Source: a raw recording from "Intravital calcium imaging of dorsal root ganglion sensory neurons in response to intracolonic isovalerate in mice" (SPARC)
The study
The authors image sensory neurons in the intact L6 dorsal root ganglion of isoflurane-anaesthetised male and female mice while isovalerate (200 μM) is given into the colon through a rectal catheter. A separate group receives alosetron, a 5-HT3 receptor antagonist, 10 minutes beforehand, to test for a serotonergic contribution.

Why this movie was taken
It is one recording of many in the collection, from the isovalerate enema group (no alosetron), and was not chosen for what it shows. The ganglion was exposed by laminectomy and the spine held in a stereotactic frame on a confocal microscope. Grey is GCaMP6s in NaV1.8 neurons, a calcium sensor that is brighter when calcium rises. Single panel, 373 frames, about 1 per second, 0 to about 378 s; 1.66 µm per pixel. Frames are lightly smoothed, gamma 0.7, with one contrast for the whole movie; movement is not corrected. The time of the enema, and whether this file covers baseline, delivery or a later step, are not recorded, so a change cannot be tied to the stimulus from the movie alone.

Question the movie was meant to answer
Does the calcium signal of individual neurons in the ganglion change during the recording, and if so in which cells, when and for how long?

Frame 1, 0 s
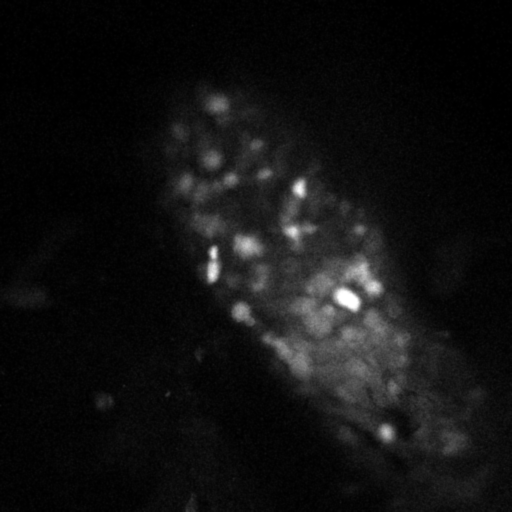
The L6 dorsal root ganglion holds the cell bodies of pseudounipolar sensory neurons, each with one axon that splits toward the periphery and the spinal cord. NaV1.8 marks mostly nociceptors and other small-diameter afferents. When spikes invade a soma, voltage-gated channels admit calcium and GCaMP6s brightens, then fades over seconds as calcium is cleared. From other work, isovalerate, a bacterial fermentation product, stimulates enterochromaffin cells to release serotonin, which can excite nearby afferent endings through 5-HT3 receptors. The experiment asks whether that gut signal reaches the ganglion. Only a minority of L6 neurons supply the colon, so any response should be sparse.

At the start, most labelled neurons are probably near rest: many rounded somata show dim to moderate signal, scattered at one end of the ganglion and crowded toward the other, where out-of-focus cells add haze. One neuron within the crowd is far brighter than its neighbours, and a pair of narrow bright profiles lies along the ganglion's edge. These may be active, calcium-loaded through injury, or simply rich in sensor; one frame cannot separate calcium from expression or focal depth. A transient rise and fall in one cell, while its neighbours hold steady, would indicate activity.

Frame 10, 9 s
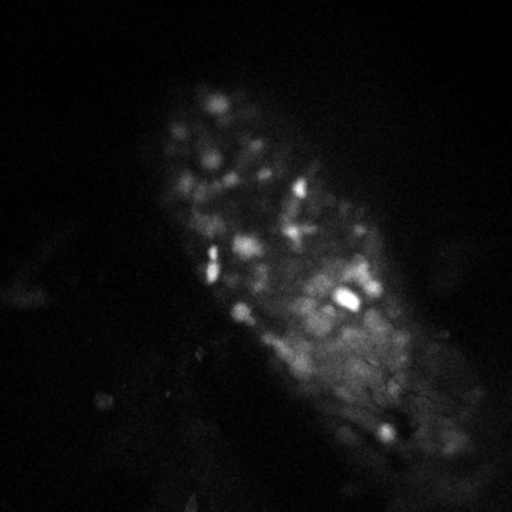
No neuron shows a clear calcium transient over these nine seconds, so the labelled population is probably quiet or firing too little to load its somata with calcium. The scattered cells and the crowded cluster keep nearly the same relative brightness.

The brightest neuron also stays bright. GCaMP6s signal from one brief burst usually falls within a few seconds, so a single burst just before recording is an unlikely explanation. Sustained calcium, from continuous firing or damage, or abundant sensor both remain possible. Its centre is already at the display limit, so calcium could rise there without showing. The paired profiles at the ganglion's edge likewise persist, which argues against a short discharge there.

Most somata dim together by a few per cent and look slightly softer while the ganglion shifts by about half a micrometre. A change shared by so many cells fits settling of the tissue or light bleaching of the sensor better than a fall in calcium in every neuron. This stretch gives a short reference for later changes, though not necessarily a pre-enema baseline.

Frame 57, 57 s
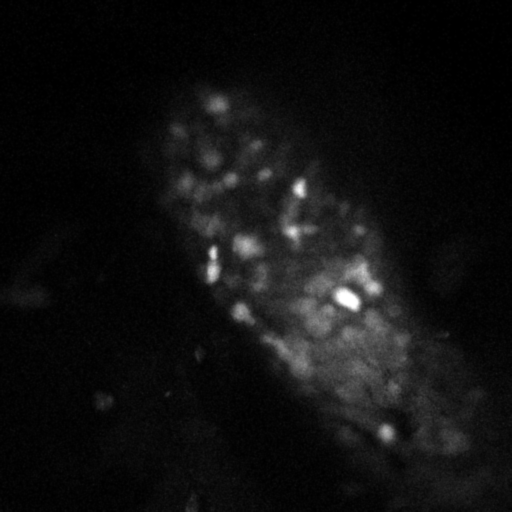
A small neuron on the outer flank of the sparse end, beyond the paired profiles, has probably fired a burst in this first minute. Its soma brightens from about 10 s, peaks at 16 to 17 s at roughly one and a half times its starting level, and is back down by 21 s, with a weaker rise near 53 s. Neighbouring somata do not follow it, so calcium entering during spikes and then being cleared fits better than a focal shift. Most other cells stay quiet, although one or two spikes in a soma could go undetected.

Other neurons may be coming down from earlier activity. A rounded soma within the sparse end loses about a fifth of its signal between 9 and 57 s, and one at the far dim end loses about a quarter, while nearby steady cells lose only a few per cent. Bleaching alone should not single them out; slow calcium recovery, waning tonic firing or a local tilt could.

The brightest neuron stays clipped at the display limit and the paired profiles hold nearly level, so neither reports a discharge.

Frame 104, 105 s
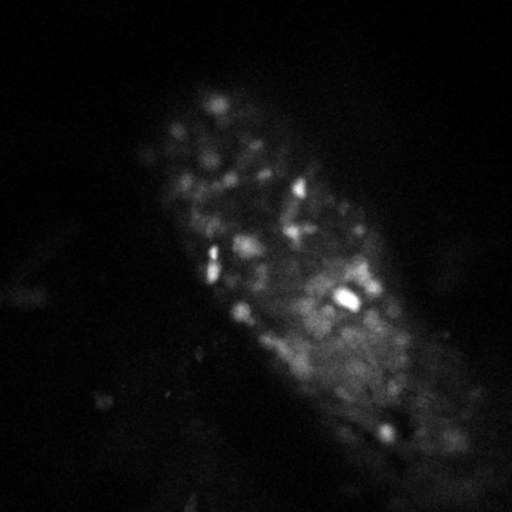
Two small neurons far apart in the ganglion fire near the end of this interval. One lies on the same edge as the paired profiles, further toward the crowded cells: it starts to brighten at about 97 s and is roughly 70% above its resting level at 104 s. The other, at the outer margin of the sparse end about 370 µm away, is almost invisible until 101 s and then nearly triples by 104 s. GCaMP6s is dim at resting calcium, so a silent cell can stay hidden until spikes open its calcium channels.

Faint somata at the far dim end brighten slightly at about the same time. A focal shift is a weak explanation, because steady cells across the ganglion change by no more than a few per cent and the definition of the fine dark lines hardly alters. Near-coincident firing could mean a shared input, but with so few cells chance is as likely.

The soma within the sparse end that was fading keeps doing so slowly. The paired profiles hold their level and the brightest neuron remains at the display limit.

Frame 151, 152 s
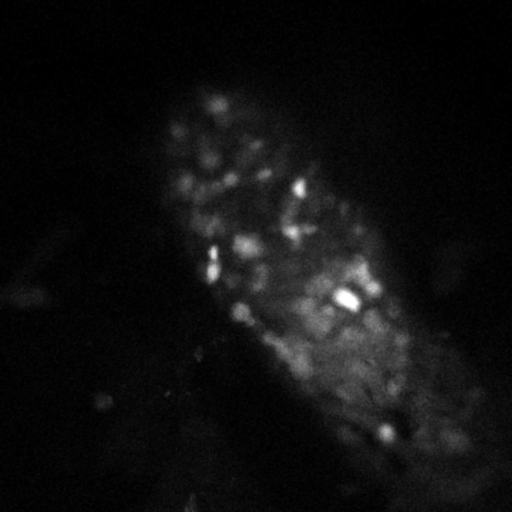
The two neurons that fired near 104 s clear their calcium within seconds. The one on the paired-profile edge loses half its rise by about 107 s and is at rest by 110 s; the faint one at the outer margin of the sparse end falls to half by about 109 s and is gone by 113 to 115 s. These separate, quick declines, with steady neighbours, fit the end of brief bursts followed by pumping and sequestration of calcium.

A third neuron behaves differently. The small soma on the opposite edge, between the sparse end and the crowded region, has been bright since the start of the recording. It dims from about 121 s, reaches roughly half its earlier level by 136 to 145 s, then recovers slightly by 152 s. It had probably been firing steadily and then paused, since ongoing firing can hold calcium above its true resting level, and blocking the nerve reveals that lower level in other ganglia (PMC11017743). A local tilt is less likely but not excluded.

The brightest neuron stays clipped and the paired profiles change by only a few per cent, so activity here is sparse and not ganglion-wide.

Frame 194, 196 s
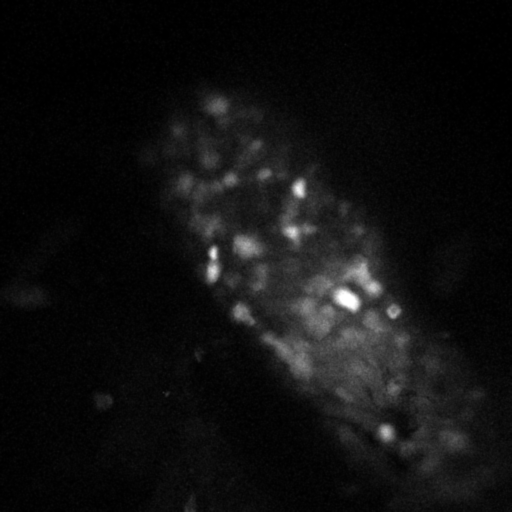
Activity builds through this interval and ends in the busiest moment so far. The neuron at the outer margin of the sparse end fires again near 157 and 167 s, and a faint soma at the far dim end brightens with the first of these. The edge neuron that had dimmed by 136 s climbs to a broad peak at about 180 s. At 185 s a small soma just beyond the paired profiles and another at the far dim end brighten together, and both do so again at about 195 s.

The clearest response is in a small neuron beside the brightest cell. Its soma starts to rise at 189 to 191 s and reaches about three times its resting level at 194 to 196 s as a ring with a darker centre. GCaMP6s is largely kept out of the nucleus, so the ring fits calcium entering the cytoplasm during spiking.

At least seven neurons at both ends of the ganglion are raised between 193 and 196 s, while steady cells vary by only a few per cent. Near-coincident firing could reflect a shared input, such as a gut or mechanical stimulus, though the movie does not show what it is.

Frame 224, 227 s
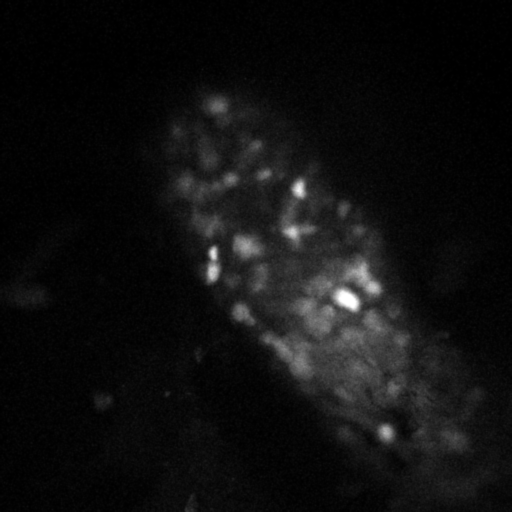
The neurons that fired together near 196 s now recover at very different speeds. The ring-shaped neuron beside the brightest cell loses half its rise by about 199 s and most of it by 201 s, then shows a small second rise at 206 s before settling by about 212 s: a brief burst, a weaker one, and calcium removal. One soma at the far dim end is dark again by 201 s. Two others there stay high until about 216 s and then fade, so they probably kept firing; calcium held and released by mitochondria is an alternative.

Several other small neurons fire in turn. The soma just beyond the paired profiles flashes at 208 and 222 s, and a faint one near the outer margin of the sparse end doubles at 218 s. A neuron along the edge between the sparse end and the brightest cell rises at 222 s and again at 227 s. Larger somata hold steady, so these are separate discharges and not movement. The cluster near 196 s was thus followed by staggered bursts in some of the same cells and in new ones, with most of the population still quiet.

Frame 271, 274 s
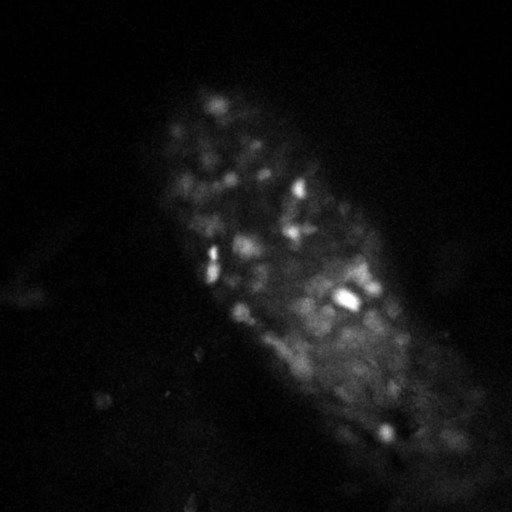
The small neuron that brightened at 222 to 227 s has cleared most of its calcium, which supports a brief discharge. Its soma, along the edge between the sparse end and the brightest cell, falls to half by about 231 s and is at rest by 235 s. A neighbour slightly closer to the brightest cell rises as the first fades, peaks at about 236 s at roughly twice its resting level and is largely down by 243 s. It fires again between 259 and 268 s, nearly doubling at 262 s. This is the neuron that had been raised from the start and dimmed by 136 s, so it has moved from steady signal to separate bursts. Focus loss would be expected to change both neighbours together, so their timing favours separate spiking.

The sequence could reflect afferents receiving the same input at different delays, or unrelated spontaneous firing; the movie cannot distinguish these or identify colonic neurons.

The two persistently raised somata at the far dim end reach rest soon after 230 s. The ring-shaped neuron beside the brightest cell stays faint until a slight rise at 274 s. Most other somata hold steady, so visible activity is sparser than near 196 s.

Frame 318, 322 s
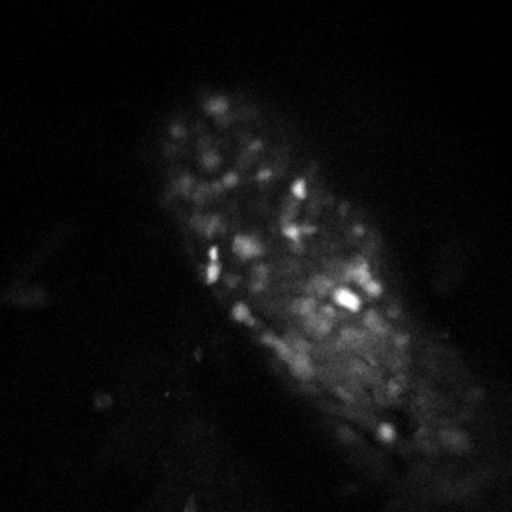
A neuron within the sparse end discharges strongly and then clears its calcium slowly. It is the soma that had been fading since the start. It begins to rise at about 278 s, climbs to nearly five times its resting signal by 286 s and stays high until about 294 s. It then loses half its rise by 302 s and is still about a sixth of the rise above its starting level at 322 s. Nearby somata hold steady, so a focal shift is a poor explanation. The high plateau of some 10 s suggests sustained firing, and the long tail suggests firing that tapered off or calcium released slowly by mitochondria; the movie cannot tell these apart. The ring-shaped neuron, by contrast, lost half its rise in about 3 s.

Three other small neurons also fire. The ring-shaped one rises weakly near 280 s. The soma on the paired-profile edge that fired at 104 s flashes at about 284 and 309 s. The repeatedly active neuron on the opposite edge is raised at 299 s, weaker at 306 s and brighter again from 314 s.

The paired profiles change little. Activity remains sparse and staggered, with no link to the enema established.

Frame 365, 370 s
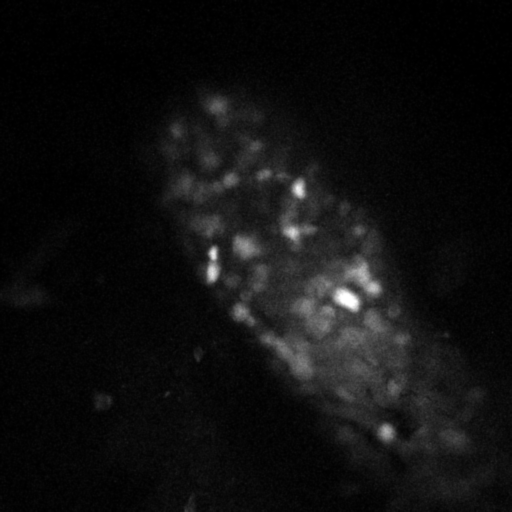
Repeated bursting dominates this interval. The small afferent along the edge between the sparse end and the brightest cell is still raised at 330 s, fades to low levels by 345 to 354 s and brightens again from about 360 s. On the opposite edge, the soma beside the crowded region that fired at 104 s has its strongest spell, with a burst at 337 s and a longer one from about 350 to 363 s. A neuron at the far dim end brightens at 355 s and more weakly at 364 s.

At 363 s a soma just inside the first of these neurons lights up as a faint ring about 30 µm across and is gone by 367 s. Its rise coincides roughly with its neighbour's new burst, so a common input or local coupling is possible, but one coincidence is weak evidence.

From about 367 s two more small somata brighten, one beside a bright neuron in the sparse region and one near the paired profiles. Both have about doubled by 370 s. Steady cells around them change by only a few per cent, so firing is likelier than movement. The slow responder in the sparse end has nearly returned to rest. Spontaneous and evoked firing look the same here.

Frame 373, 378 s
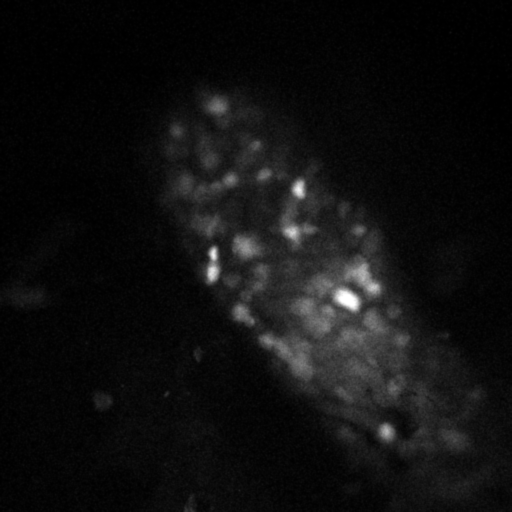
Several small neurons are still active as the recording stops. The soma near the paired profiles, which had brightened by 370 s, sinks until about 374 s and then rises to a second, slightly higher level by 378 s, a repeat burst. The soma on the same edge beside the crowded region starts another rise at about 376 s, and one at the far dim end does the same. A larger soma at the tip of the sparse end gains about a quarter between 371 and 377 s. The profile beside the bright neuron in the sparse region only decays, losing about half its rise by 375 s, as expected when a burst ends. Steady cells vary by only a few per cent, so a focal movement does not account for these separate changes.

Across the movie, at least fifteen neurons probably fired, many more than once, in bursts that cleared within seconds and a few raised states of 20 to 30 s. Most of the labelled population stayed quiet. The brightest neuron was clipped throughout, so abundant sensor and chronic calcium loading cannot be separated. Without the enema time, spontaneous and gut-evoked firing remain indistinguishable.

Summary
NaV1.8 sensory neurons in the L6 ganglion carry signals from peripheral tissues to the spinal cord. Spikes that invade a soma admit calcium, which brightens GCaMP6s until pumps and organelles clear it. Most labelled neurons held steady for 378 s, but at least fifteen, most of them small, probably fired, many repeatedly. Scattered early bursts (17 s, and two cells near 104 s) gave way to a cluster at 193 to 196 s, when at least seven neurons at both ends of the ganglion were raised. The clearest was a ring-shaped soma beside the brightest cell, about three times its resting level at 194 to 196 s and mostly down by 201 s. Staggered bursts followed. One edge neuron was raised from the start, dimmed by 136 s, then fired at about 180, 236, 262, 299, 328 and 362 s. A soma in the sparse end faded slowly from 0 s, fired strongly at 278 to 294 s and recovered over about 30 s. Several neurons were still active at the end.

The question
The movie answers this partly. Calcium signal changes in individual neurons, in a scattered minority and never across the whole ganglion. The firmest cases are the ring-shaped soma (189 to 205 s), the sparse-end soma (278 to about 320 s) and the repeatedly active somata on the two edges. The faint somata at 104, 196 and 370 s are also probably firing, because they brighten as separate cells while steady neurons vary by only a few per cent and sideways movement stays below about 1 µm. Transients mostly last about 5 to 15 s, with some raised states of 20 to 30 s. The movie cannot show whether isovalerate caused any change, or which cells supply the colon, which are under a tenth of L6 neurons in other work (PMC6513768). Another isovalerate recording and an alosetron-pretreated one from this dataset also contain scattered, staggered transients, so this pattern alone does not mark a serotonergic response.

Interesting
1. At least seven neurons, some several hundred micrometres apart, were raised together at 193 to 196 s, and two of them had fired together at 185 s. The ganglion's tiny movements also became more regular from about 175 s, perhaps a change in breathing. A gut or mechanical input, clustered firing as seen after nerve injury (PMC12140901), or chance could explain this; confidence in the coincidence is fairly high, in any cause low. Recording the enema time and breathing, and blocking the nerve, would test it.

2. The ring-shaped neuron lost half its rise in about 3 s, the sparse-end neuron in about 8 s after a 10 s plateau, and two far-end somata stayed high for some 20 s. They may differ in firing duration or in calcium buffering and mitochondrial uptake. I am fairly sure of the difference, not of its cause. Matched spike trains evoked by nerve stimulation, with mitochondrial uptake blocked, would separate these.

3. Two somata faded slowly while steady neighbours lost little: the sparse-end neuron over about 270 s, and the edge neuron between about 100 and 140 s. Both later fired, so they may have begun in a raised, tonically active state; nerve block reveals such hidden baselines elsewhere (PMC11017743). Confidence is moderate, because a slow local tilt could contribute. Lidocaine on the nerve and a calcium-insensitive reference fluorophore would test this, and lower gain would unclip the brightest neuron.

